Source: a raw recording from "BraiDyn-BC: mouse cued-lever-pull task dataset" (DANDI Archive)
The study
A dataset collected from 25 mice over 15 training sessions. Water-restricted, head-fixed mice learned to pull a lever with the right forelimb within 1 s of a tone and hold it for a water drop, while the dorsal cortex was imaged.

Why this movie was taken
It is one of many recordings and was not chosen for what it shows. Awake female VG1-GC#73 (VGluT1-Cre::Ai162, 115 days old), training day 1. GCaMP6s in excitatory neurons reports population calcium, not single cells, through the intact skull. Left panel: blue-excited fluorescence, fixed contrast, gamma 0.8, motion-corrected. Right panel: blue minus violet dF/F, brighter = more active, against each pixel's 25th percentile in this clip, -5.2% (black) to +27.7% (white); some blood-flow signal may remain on vessels. Olfactory bulbs at top, visual cortex at bottom, left hemisphere on the left. Clip 0-59.4 s, 199 frames about 0.3 s apart, each averaging 9 raw frames, so faster changes are blurred; scale not recorded. Tones (0.2 s) without a pull in time: 3.8, 8.4, 13.2, 17.8, 22.3, 27.0, 31.4, 35.9, 40.7, 45.7, 50.4 s; tone with successful pull: 54.8 s. Water 55.1 s; lever pulled 55.1-57.1 s; licks 55.2-56.7 s.

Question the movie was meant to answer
How does cortex-wide activity relate to tones, movement and reward early in training?

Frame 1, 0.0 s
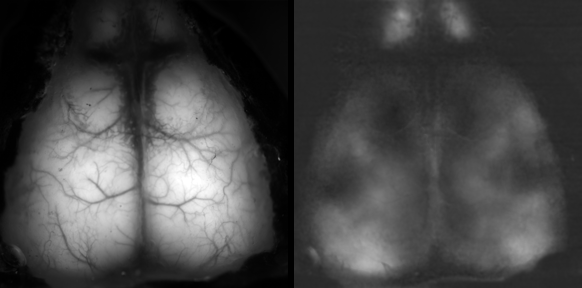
The dorsal cortex of an awake mouse works here as a linked set of areas: frontal motor cortex, somatosensory cortex behind and lateral to it, retrosplenial cortex along the midline and visual cortex at the back, with the olfactory bulbs in front. Excitatory neurons in each area fire, calcium enters them and GCaMP6s brightens. Each pixel sums many cells and their processes, and the sensor's slow decay outlasts the spikes. Long-range and callosal axons couple areas within and across hemispheres, while arousal and movement shift them together. The experiment asks how this network responds to a tone whose meaning is barely learned, and to a forelimb pull, licking and water.

The first tone is 3.8 s away, so this is ongoing activity, not a cued response. Excitatory populations are most active relative to their own baseline in posterolateral visual cortex of both hemispheres (about 14%) and in both olfactory bulbs, with weaker activity (5-7%) in the presumed limb-trunk territory and along the anterolateral margins. Medial frontal cortex and the lateral somatosensory patches, probably whisker cortex, are near baseline, giving no sign of strong motor engagement. The near-mirror pattern fits callosal coupling or shared subcortical drive. Bulb activity probably reflects sniffing or odour input, though breathing was not reported. The faint midline streak follows the large sinus and may be residual blood signal.

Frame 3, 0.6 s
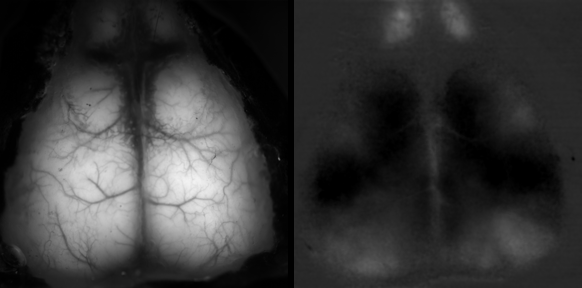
Excitatory activity falls together across most of the dorsal cortex, more than 3 s before the first tone, so this is a spontaneous change of state. The already weak medial frontal and lateral somatosensory patches, probably including the whisker area, drop below baseline within 0.3 s; by 0.6 s they reach the display floor, which hides their full depth, and spread toward each other in both hemispheres. The largest measured losses, about 7-11 points, are in the presumed limb-trunk territory and in visual cortex, which nevertheless stays above baseline. The bulbs change less.

Such symmetry suggests that shared thalamic or neuromodulatory drive was withdrawn. The load sensor reads only 0.3 of its session average over these 2 s, so the end of a large body movement is an unlikely cause, although whisking was not recorded. Firing probably dropped sharply, because GCaMP6s decay slows the visible fall. Residual blood signal could add to it, but the broad areal pattern does not follow vessels. The midline sinus and its branches now stand out as cortex dims around them, supporting a vascular origin for that streak.

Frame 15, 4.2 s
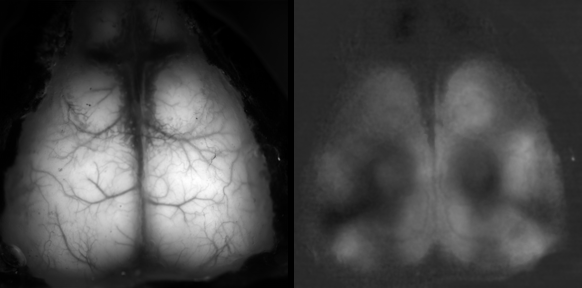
About 0.4 s after the first tone, excitatory populations are active together across much of the dorsal cortex. Retrosplenial cortex on both sides of the midline changes most clearly, going from below baseline just before the tone (-2 to -3%) to about 9%. Posterolateral visual areas recover almost as steeply, and frontal motor and lateral somatosensory cortex strengthen, more on the right. The central somatosensory territory, probably limb and trunk, lags as a weaker island. There was no timely pull, and the load sensor stays at its low resting level (0.2 of the session average), so arousal or orienting to the sound, perhaps with whisking, is likelier than a postural movement or a learned motor command.

One trial cannot show that the tone caused it. After a deeper trough at 1.2 s, the right frontal and lateral patches were already active at 1.8 s, and frontal cortex was rising again by 3.3-3.6 s. Spontaneous fluctuation therefore overlaps any response; the retrosplenial and visual rise fits the tone's timing best. The bulbs rebounded at 2.4 s but have now dropped to baseline or below, so they do not simply follow cortical state; a change in sniffing is possible.

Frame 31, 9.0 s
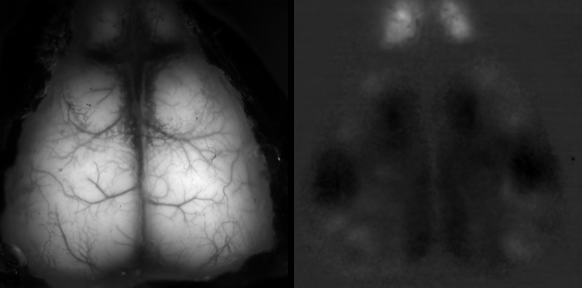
A bilateral sensorimotor episode builds after the first tone and then collapses. By 5.1 s excitatory cells in lateral somatosensory cortex, probably the whisker area, are strongly active, more so on the right. The lagging limb-trunk territory has joined, and by 5.7 s activity is concentrated in lateral somatosensory and medial frontal motor patches. These regions are reciprocally connected in mice, so a whisking or facial movement bout is plausible but unverified; the load sensor stays low (0.2-0.4 of its session average), so little body movement went with it. Activity then spreads along the anterolateral margin by 6.6 s, fades posteriorly by 7.5 s, and drops broadly by 8.1 s.

The second tone at 8.4 s does not reverse this: left visual cortex is briefly active around the tone, but at 9.0 s retrosplenial cortex is below baseline and the formerly most active patches are deepest. This weakens the earlier tone-retrosplenial link and suggests that internal state, perhaps with facial movement, dominates. Reduced firing probably explains the troughs, though delayed blood-volume residue could deepen them. The bulbs brighten as cortex quiets, as at 2.4 s, hinting at opposed states, perhaps involving altered sniffing.

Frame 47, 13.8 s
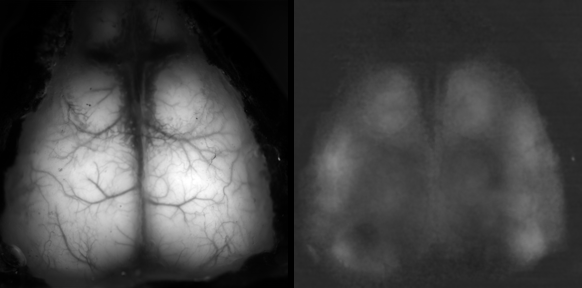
The cortex keeps swinging irregularly between active and quiet states within 1-2 s, recruiting different areas each time. After the trough, excitatory cells in lateral somatosensory and medial frontal cortex rebound by 9.9 s, while the presumed limb-trunk territory sits below baseline. By 10.5 s activity favours anterolateral frontal, retrosplenial and posterolateral visual cortex, with the limb-trunk area still weakest, especially on the right. This would suit whisking or arousal without limb movement: the load sensor stays low (about 0.3 of its session average), though whisking was not measured. Almost everything drops by 11.4-11.7 s and recovers by 12.3 s.

At 12.9 s frontal and lateral somatosensory cells remain active but retrosplenial and right visual cortex have dimmed, the right visual area into a trough at the time of the third tone (13.2 s). By 13.8 s, 0.6 s after that tone, retrosplenial and right visual areas have recovered. This resembles the first tone, yet equal or stronger posterior rises at 10.5 and 12.3 s had no tone just before them, so a sound response remains unproven.

The bulbs brighten again in the 11.4 s trough and fade in active phases, strengthening the opposed-state pattern; its cause, perhaps breathing or shared neuromodulation, is unknown.

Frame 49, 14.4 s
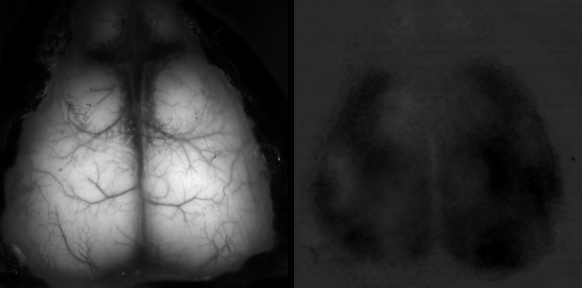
Excitatory drive collapses across the dorsal cortex within 0.6 s, ending the active phase about 1.2 s after the third tone. Posterior cortex leads: visual populations, already in troughs around the tone and only briefly recovered at 13.8 s, are below baseline again on both sides by 14.1 s, while medial frontal and lateral somatosensory cells, especially on the left, are still weakly active. By 14.4 s the trough covers most of both hemispheres and is deepest in right lateral sensory and visual cortex and along the anterolateral margins. Medial frontal cortex is left near baseline.

Loss of shared thalamic or arousal drive could silence many areas this quickly; the load sensor stays low (0.2-0.3 of its session average), so the end of a body-movement bout is not supported, though whisking could have stopped unseen. Delayed blood-volume residue may exaggerate the depth. Activity grew at this delay after the first tone, so the sound has not set a consistent cortical course. The bulbs brighten only faintly, offering weak support for the opposed-state pattern.

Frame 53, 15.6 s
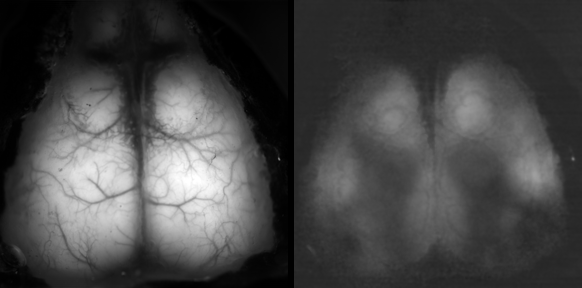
Excitatory activity returns area by area, with no new tone; the last came 2.4 s before this frame. The quiet zone shifts before it lifts: it is deepest along the anterolateral margins at 14.7 s, in lateral somatosensory and left visual cortex at 15.0 s, and in visual cortex on both sides, larger on the right, at 15.3 s. Right visual cortex had been deeply quiet at 14.4 s and nearly recovered between, so it dips twice; areas leave the trough at different times, but one wave of silence passing backward is not established.

Medial frontal motor cells lead the recovery, rising clearly by 15.3 s. By 15.6 s they are strongly active, joined by retrosplenial and lateral somatosensory cells, strongest on the right. The presumed limb-trunk territory and much of visual cortex lag. Frontal lead followed by probable whisker cortex suits whisking or renewed arousal; the load sensor is near its lowest (0.2 of its session average), so a body movement is unlikely. The faint edge relief around the bulbs at 15.3 s reflects a shift of about a tenth of a pixel, too small to make this areal pattern. The bulbs dip only slightly as cortex activates.

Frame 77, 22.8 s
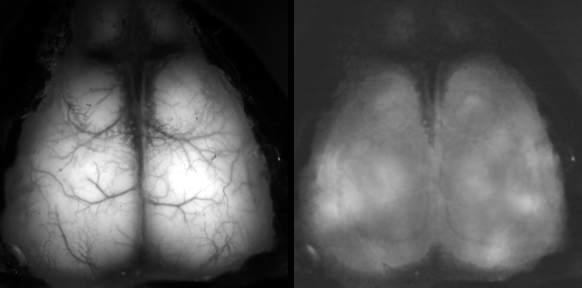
Excitatory populations across both hemispheres become active together by 22.8 s, the broadest activation so far, but the rise begins before the fifth tone (22.3 s). Midline, medial frontal and whisker cells are already climbing at 22.2 s, and the presumed limb-trunk territory reverses from paired troughs at 21.6 s to above baseline by 21.9 s. The tone can at most have amplified it: limb-trunk activity doubles to about 15% by 22.8 s, especially on the left. Body movement averages about 1.0 of its session level over 22-24 s, the first clear load-sensor rise, so a body movement with sensory feedback probably joined these areas; no pull followed in time. Raw fluorescence also brightens, supporting a real calcium rise, although blood residue may contribute along vessels.

Earlier, activity shifts at 16.8 s to right lateral somatosensory and posterolateral visual cortex, then ebbs. By 19.2 s, 1.4 s after the fourth tone, only lateral somatosensory and medial frontal patches stand out. These surge on both sides at 19.8 s, 2 s after the tone and too late for a direct response, and by 20.4 s most cortex is quiet.

The bulbs brighten during the 20.4 s quiet but remain faintly active now, so their opposition to cortex is not strict.

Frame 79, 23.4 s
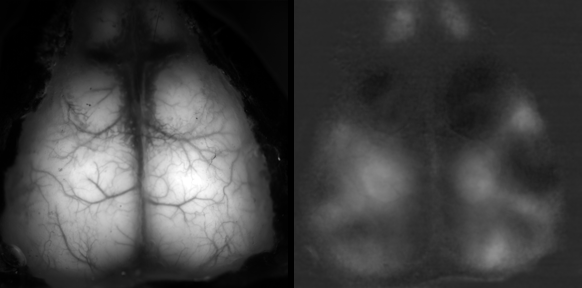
The broad activation breaks up within 0.6 s, about 1.1 s after the fifth tone, as excitatory populations shut down area by area. Frontal motor cortex leads: it has faded on both sides by 23.1 s and is below baseline by 23.4 s, most widely on the right. The collapse after the third tone began in visual cortex, so there is no fixed order of silencing. Right lateral somatosensory cells, probably whisker, also fall below baseline, while the presumed limb-trunk territory stays active in both hemispheres. A right anterolateral patch, perhaps orofacial somatosensory cortex, a strip behind the whisker area and right visual cortex also persist.

Limb or postural feedback outlasting a brief movement could explain this, with slow GCaMP6s decay prolonging the signal; the frontal trough probably reflects reduced firing, perhaps deepened by blood-volume residue. With no timely pull, it gives no evidence of sustained lever-directed motor drive. Both bulbs brighten as cortex quiets, again supporting their loose opposition.

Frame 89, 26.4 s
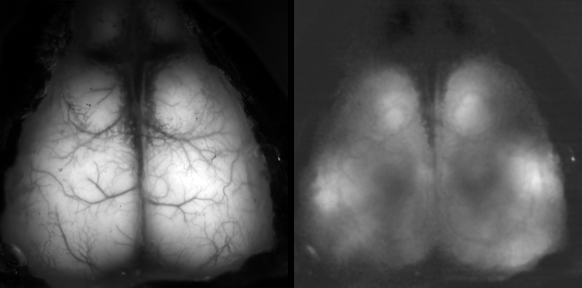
Excitatory populations pass from a deep quiet state to strong sensorimotor activation before the sixth tone, due at 27.0 s. The load sensor reads only 0.1-0.2 of its session average, so an internal state change, perhaps with whisking, is a likelier driver than a body movement. Frontal and lateral somatosensory firing bottoms out at 24.0-24.3 s, while the limb-trunk islands fade; right visual cortex also falls at 24.0 s except for a small medial focus that brightens by 24.3 s. Recovery then starts in retrosplenial and adjacent midline cortex at 24.6 s, joined by left visual cortex by 24.9 s, but much of this posterior activity ebbs as frontal motor and lateral somatosensory cells rise at 25.2-25.5 s. By 26.4 s these two regions are strongest on both sides, with right posterolateral visual cortex also active; limb-trunk, retrosplenial and anterolateral cortex are weaker.

The frontal-whisker pairing again suits a whisking or facial bout, though neither was measured. Frontal cortex led at 15.3 s, so recovery has no fixed order, and untimed retrosplenial activity further weakens its link to tones. The bulbs fall below baseline as cortex activates, extending their loose opposition.

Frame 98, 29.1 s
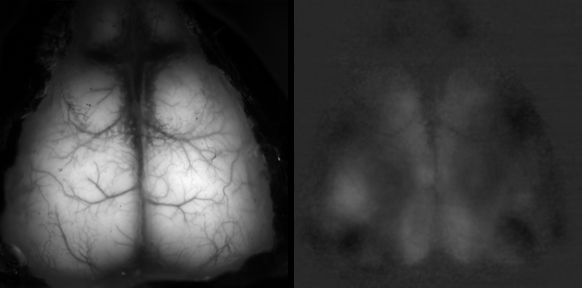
Excitatory activity moves through the cortex in stages and then collapses, and the sixth tone (27.0 s) falls in the middle. The presumed limb-trunk territory joins the frontal and whisker areas by 26.7-27.0 s, too early to be a sound response. The load sensor is at its lowest so far (0.1 of its session average), so this shared activation probably does not come from a body movement; broad arousal is likelier, and it shows that limb-trunk cells can be active in a still mouse. Retrosplenial cells fade meanwhile. By 27.6 s posterolateral visual populations peak, mostly on the right; this fits a tone- or arousal-linked boost, but that area was already active beforehand.

Frontal and somatosensory firing ebbs by 28.2 s. Retrosplenial and adjacent midline cells recover by 28.8 s to 8-9%, while limb-trunk cells have sunk to only 2-3%, still above baseline. By 29.1 s little remains beyond the left whisker area and midline strips, while visual cortex has focal troughs on both sides, perhaps deepened by blood-volume residue after its peak. The bulbs stay slightly below baseline in this quiet phase, weakening their opposition to cortex.

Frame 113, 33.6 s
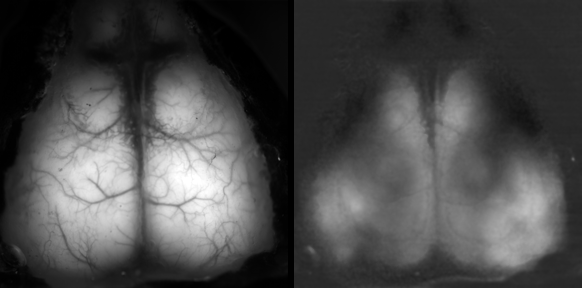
The cortex swaps one body-related network for another. By 30.6 s excitatory cells in the presumed limb-trunk territory rise on both sides, and at 31.2 s they stay active as frontal motor, lateral somatosensory and parts of visual cortex fall below baseline. The same motif appeared at 23.4 s, but here it starts before the seventh tone (31.4 s), so it need not be evoked by sound. A small postural or limb movement with lingering feedback is plausible: the load sensor averages 0.4 of its session level over 30-32 s, about twice the value in the windows on either side.

By 32.1 s the limb-trunk islands have faded, lateral somatosensory activity is returning, and left visual cortex is in a deep trough. After another brief, broad dip at 32.4 s, medial frontal, lateral somatosensory and right posterolateral visual populations surge by 33.0 s; by 33.6 s activity spans posterior cortex, strongest in right lateral and visual areas, while anterolateral frontal cortex stays low. This surge, over 1 s after the tone, better suits renewed arousal or whisking than a direct auditory response. The bulbs brighten strongly at 31.2 s and then dip, restoring support for their loose opposition to cortex.

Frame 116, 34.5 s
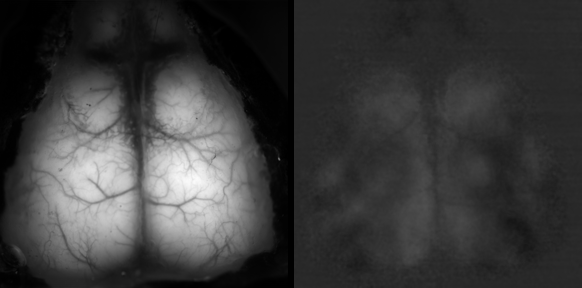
The posterior surge ends within 0.9 s as excitatory populations fall silent in sequence, starting with right posterolateral visual cortex. Those cells have already dimmed by 33.9 s, while a compact lateral somatosensory patch, probably whisker cortex, stays strongly active on both sides. By 34.2 s that patch has faded too, leaving retrosplenial and adjacent midline strips relatively prominent; by 34.5 s most cortex is near baseline, with a shallow trough where right visual activity was high.

The collapse falls between tones, about 3 s after the seventh and 1.4 s before the eighth, so an internal state change or the end of a whisking bout is likelier than a cue. Given GCaMP6s's slow decay, firing probably stopped abruptly, though blood-volume residue may deepen the visual trough.

A small right limb-trunk island outlasts its surroundings, and weak frontal activity remains, broader than before. The bulbs only return toward baseline without brightening, so their opposition to cortex is weak here.

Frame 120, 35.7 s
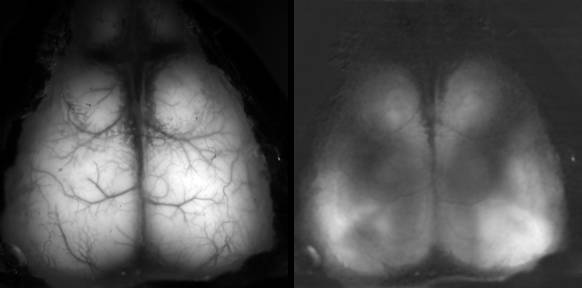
Excitatory populations in visual cortex go from silence to the strongest activity of this stretch, and the surge starts before the eighth tone (35.9 s), so the sound cannot have started it. At 34.8 s the right limb-trunk island and frontal cortex strengthen while visual cortex is still quiet. By 35.1 s a right posterolateral visual patch and a left lateral somatosensory band have switched on, with medial frontal cells rising.

The steepest step comes at 35.7 s. Activity fills a large right visual territory with a sharp medial edge, probably near the border between primary visual and more medial cortex, and extends forward into lateral somatosensory cortex. On the left it surrounds a dimmer core in visual cortex, suggesting that neighbouring areas are recruited more. Limb-trunk cells fade, relatively, on both sides.

Arousal or whisking could raise visual and whisker firing together, as in other mouse studies; asymmetric visual input is another possibility. Faint edge relief around the bulbs hints at head movement, but the areal pattern is too broad to be motion alone. The bulbs stay near baseline.

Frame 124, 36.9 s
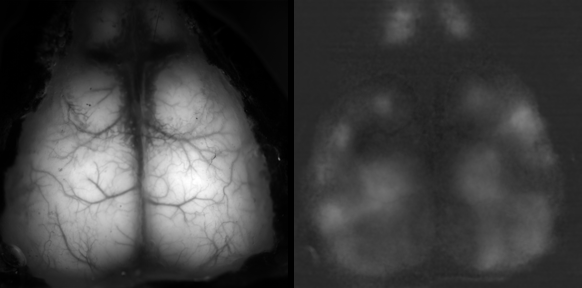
Excitatory firing peaks in visual and lateral somatosensory cortex at 36.0 s, coinciding with the eighth tone, then shuts down while body-related cortex takes over. By 36.3 s the right visual surge has about halved, from 25% to 13%, and activity is more even. The presumed limb-trunk territory, already rising before the tone, reaches about 11% by 36.6 s, when paired islands stand out beside a right anterolateral patch, perhaps orofacial. By 36.9 s these fade too, though the patch stays bright, and midline frontal and retrosplenial populations are near baseline.

The same limb-trunk motif appeared near the fifth tone, but also before the seventh. Body movement averages 0.7 of its session level over 36-38 s, up from 0.2, so a brief postural movement with lingering feedback fits. Moderate tones can elicit whisking with whole-body twitches in other mice (PMC13326863), but limb-trunk activity was climbing before this one. No timely pull followed.

Halving in 0.3 s is within the range reported for GCaMP6s in transgenic visual cortex (mean half-decay about 0.4-0.5 s, with wide spread; PMC4177405), so firing probably stopped abruptly. The bulbs brighten strongly as cortex quiets, renewing support for their loose opposition.

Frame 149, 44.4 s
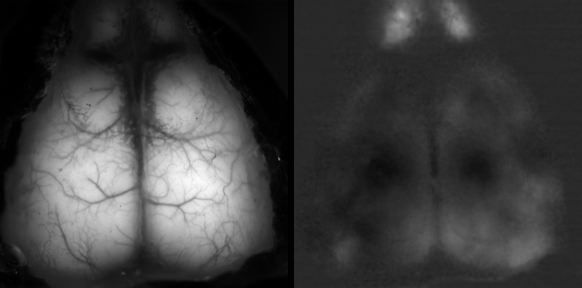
Excitatory activity alternates between sensorimotor and posterior networks, and the ninth tone (40.7 s) falls within this cycle. Lateral somatosensory cells, probably whisker, are in deep paired troughs at 38.1 s; by 39.3 s visual and midline populations are active while those troughs persist, deepest on the right. At 40.8 s the pattern has reversed, with frontal and lateral somatosensory cortex active. This is too soon after the tone for slow GCaMP6s to have built it, so whisking or arousal probably began earlier.

The presumed limb-trunk territory is silent at 40.8 s but active at 6-9% by 41.1 s, 0.4 s after the tone. By 42.0 s it and posterolateral visual cortex, stronger on the right, dominate while medial frontal cortex is at or below baseline. This is the cleanest tone-timed limb-trunk rise so far, because those at the fifth and eighth tones began before the sound. Body movement rises with it, averaging 0.4 and then 1.0 of its session level over 40-44 s, so a postural movement, possibly prompted by the sound, fits; sharp vessel outlines reflect a shift of about 0.15 pixel. Limb-trunk activity ebbs to paired troughs by 44.4 s.

The bulbs stay bright at 42.0 s despite posterior activity but are near baseline at 40.8 s, so their opposition is better described as being to frontal cortex than to cortex overall.

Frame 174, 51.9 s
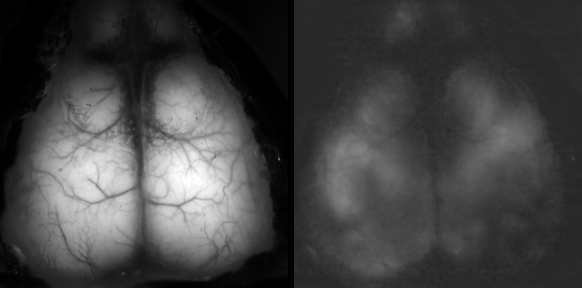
Excitatory populations keep alternating between networks, and the tenth and eleventh tones are followed by different outcomes. Frontal motor and lateral somatosensory cells are already active on both sides at 45.6 s, just before the tenth tone (45.7 s), then largely silent by 46.8 s. Only weak activity remains, mainly in left somatosensory cortex, so limb-trunk activation is not a reliable response about 1 s after a tone.

Frontal and whisker cells surge briefly at 47.7 s, with no tone near, and are ebbing by 48.0 s. Somatosensory cortex, more on the right, is moderately active at 48.9 s, and focal visual troughs appear at 49.5 s. At 50.7 s, 0.3 s after the eleventh tone, frontal cells and a right visual ring are active, but limb-trunk cortex is low. By 51.9 s the limb-trunk, forelimb and whisker areas have strengthened, especially on the left, as medial frontal activity ebbs. The load sensor stays at 0.2 of its session average from 44 to 54 s, so arousal or whisking is likelier than postural feedback.

The bulbs dip at 50.7 s and partly recover by 51.9 s, again loosely opposing frontal cortex, although they are moderately bright alongside right frontal activity at 48.9 s.

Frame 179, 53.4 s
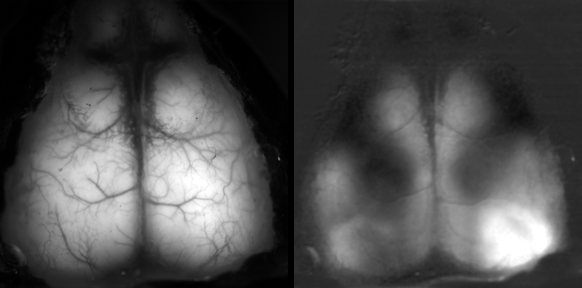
Excitatory cells in right visual cortex fire in an abrupt surge at 53.4 s, about 1.4 s before the next tone, so no cue started it. The somatosensory band fades at 52.2 s, then medial frontal motor and lateral somatosensory cells, probably whisker, strengthen on both sides through 53.1 s. Right visual activity rises modestly at 52.8 s and dips at 53.1 s before jumping to the top of the dF/F range, so the build-up is not a steady ramp. Retrosplenial and left visual populations join more weakly, while the anterolateral margins dip just below baseline and limb-trunk cortex stays near it, lowest on the left.

The frontal-whisker lead suits arousal or whisking raising visual gain, and the right bias, as at 35.7 s, could reflect input from the left visual field; neither was measured. Raw fluorescence in the area rises by about a quarter, whereas the relief around the bulbs corresponds to a shift of only about 0.16 pixel, too small to explain it, and the load sensor stays low (0.2 of its session average). Frontal activity is bilateral and limb-trunk cortex is low, giving no clear sign of preparation for a right forelimb pull. The bulbs dim as frontal cortex activates.

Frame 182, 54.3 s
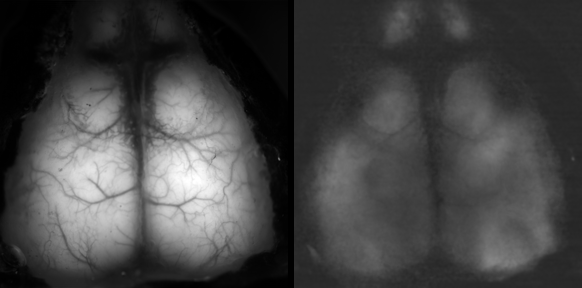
Excitatory populations in right visual cortex peak and then shut down before the twelfth tone (54.8 s), leaving a moderate, fairly even state (mostly 3-9%) just ahead of the only successful trial. At 53.7 s the surge widens and saturates the scale as the limb-trunk dips fill in. By 54.0 s it has dropped steeply, while lateral somatosensory cells, probably whisker, stay active, most clearly on the left. By 54.3 s these fade too, the right visual area keeps a weak ring around a dimmer core, and retrosplenial cortex has fallen.

The visual signal falls from at least 28% to 17% in 0.3 s and to 8% in 0.6 s. That is close to half-decay times reported for GCaMP6s in transgenic visual cortex (about 0.4-0.5 s; PMC4177405), so an abrupt stop in firing can explain it. Relief around the bulbs vanishes with it, but so small a head shift adds little.

A right anterior somatosensory island, perhaps forelimb, emerges at 54.3 s. It lies ipsilateral to the pulling limb, so it suggests postural feedback more than preparation for the pull. The bulbs brighten as frontal activity weakens, again fitting their loose opposition.

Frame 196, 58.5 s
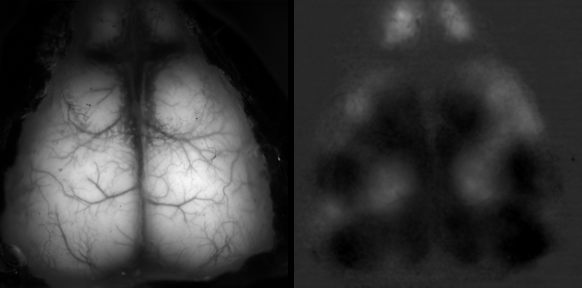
The one successful trial recruits body-related cortex while frontal cortex is already active. Frontal motor and anterolateral sensory cells are active on both sides by 54.6 s, just before the tone (54.8 s), as visual cortex sinks into troughs by 54.9 s; the tone therefore did not start this frontal activity, which may reflect arousal or preparation. At 55.2 s, with the pull just begun, sensorimotor areas step up together, limb-trunk cortex most, from about 4% to 12%. A small left patch, perhaps forelimb cortex opposite the pulling limb, peaks at 55.5-55.8 s with the lever held and the mouse licking, as medial frontal cells start to dip. Limb-trunk activity holds near 25% from 56.1 to 57.3 s, around lever release (57.1 s), then fades.

Body movement is the strongest of the clip over 56-58 s (2.6 times the session average), supporting postural and limb feedback as the source, but water and licking overlap the pull, so reward cannot be separated. Raw fluorescence also brightens there. The transient midline glow follows the sinus and is probably vascular.

By 58.5 s limb-trunk remnants and right anterolateral, perhaps orofacial, cells outlast deep frontal, whisker and visual troughs. The bulbs dim slightly at 54.9 s but brighten during the pull and stay bright, in line with movement as well as low frontal activity.

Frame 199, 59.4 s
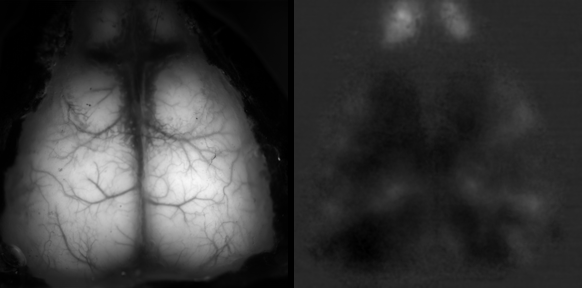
The cortex settles into a quieter state about 2 s after the lever release and last lick, as body-related activity dies away. Limb-trunk populations shrink on both sides to small remnants near their rear edge, and the right anterolateral, perhaps orofacial, patch fades more slowly. This fits waning postural and facial feedback: body movement has dropped from 2.6 to 0.7 of its session average but not yet to its resting 0.2, and GCaMP6s decay smooths the end.

The whisker troughs fill, right before left, without a frontal rebound. Visual cortex recovers toward baseline by 59.1 s, then sinks again by 59.4 s, most deeply on the left, while a weak band behind the right whisker area persists. Reversals this fast are hard to explain by slow blood-volume residue alone, so shifting local firing probably contributes. The bulbs stay bright while frontal cortex is low, fitting their loose opposition.

Across this clip, limb-trunk activity follows measured body movement, while the larger frontal, whisker and visual swings occur mostly in a nearly still mouse and follow internal state, perhaps with whisking, more consistently than tones; one rewarded pull cannot isolate a reward response.

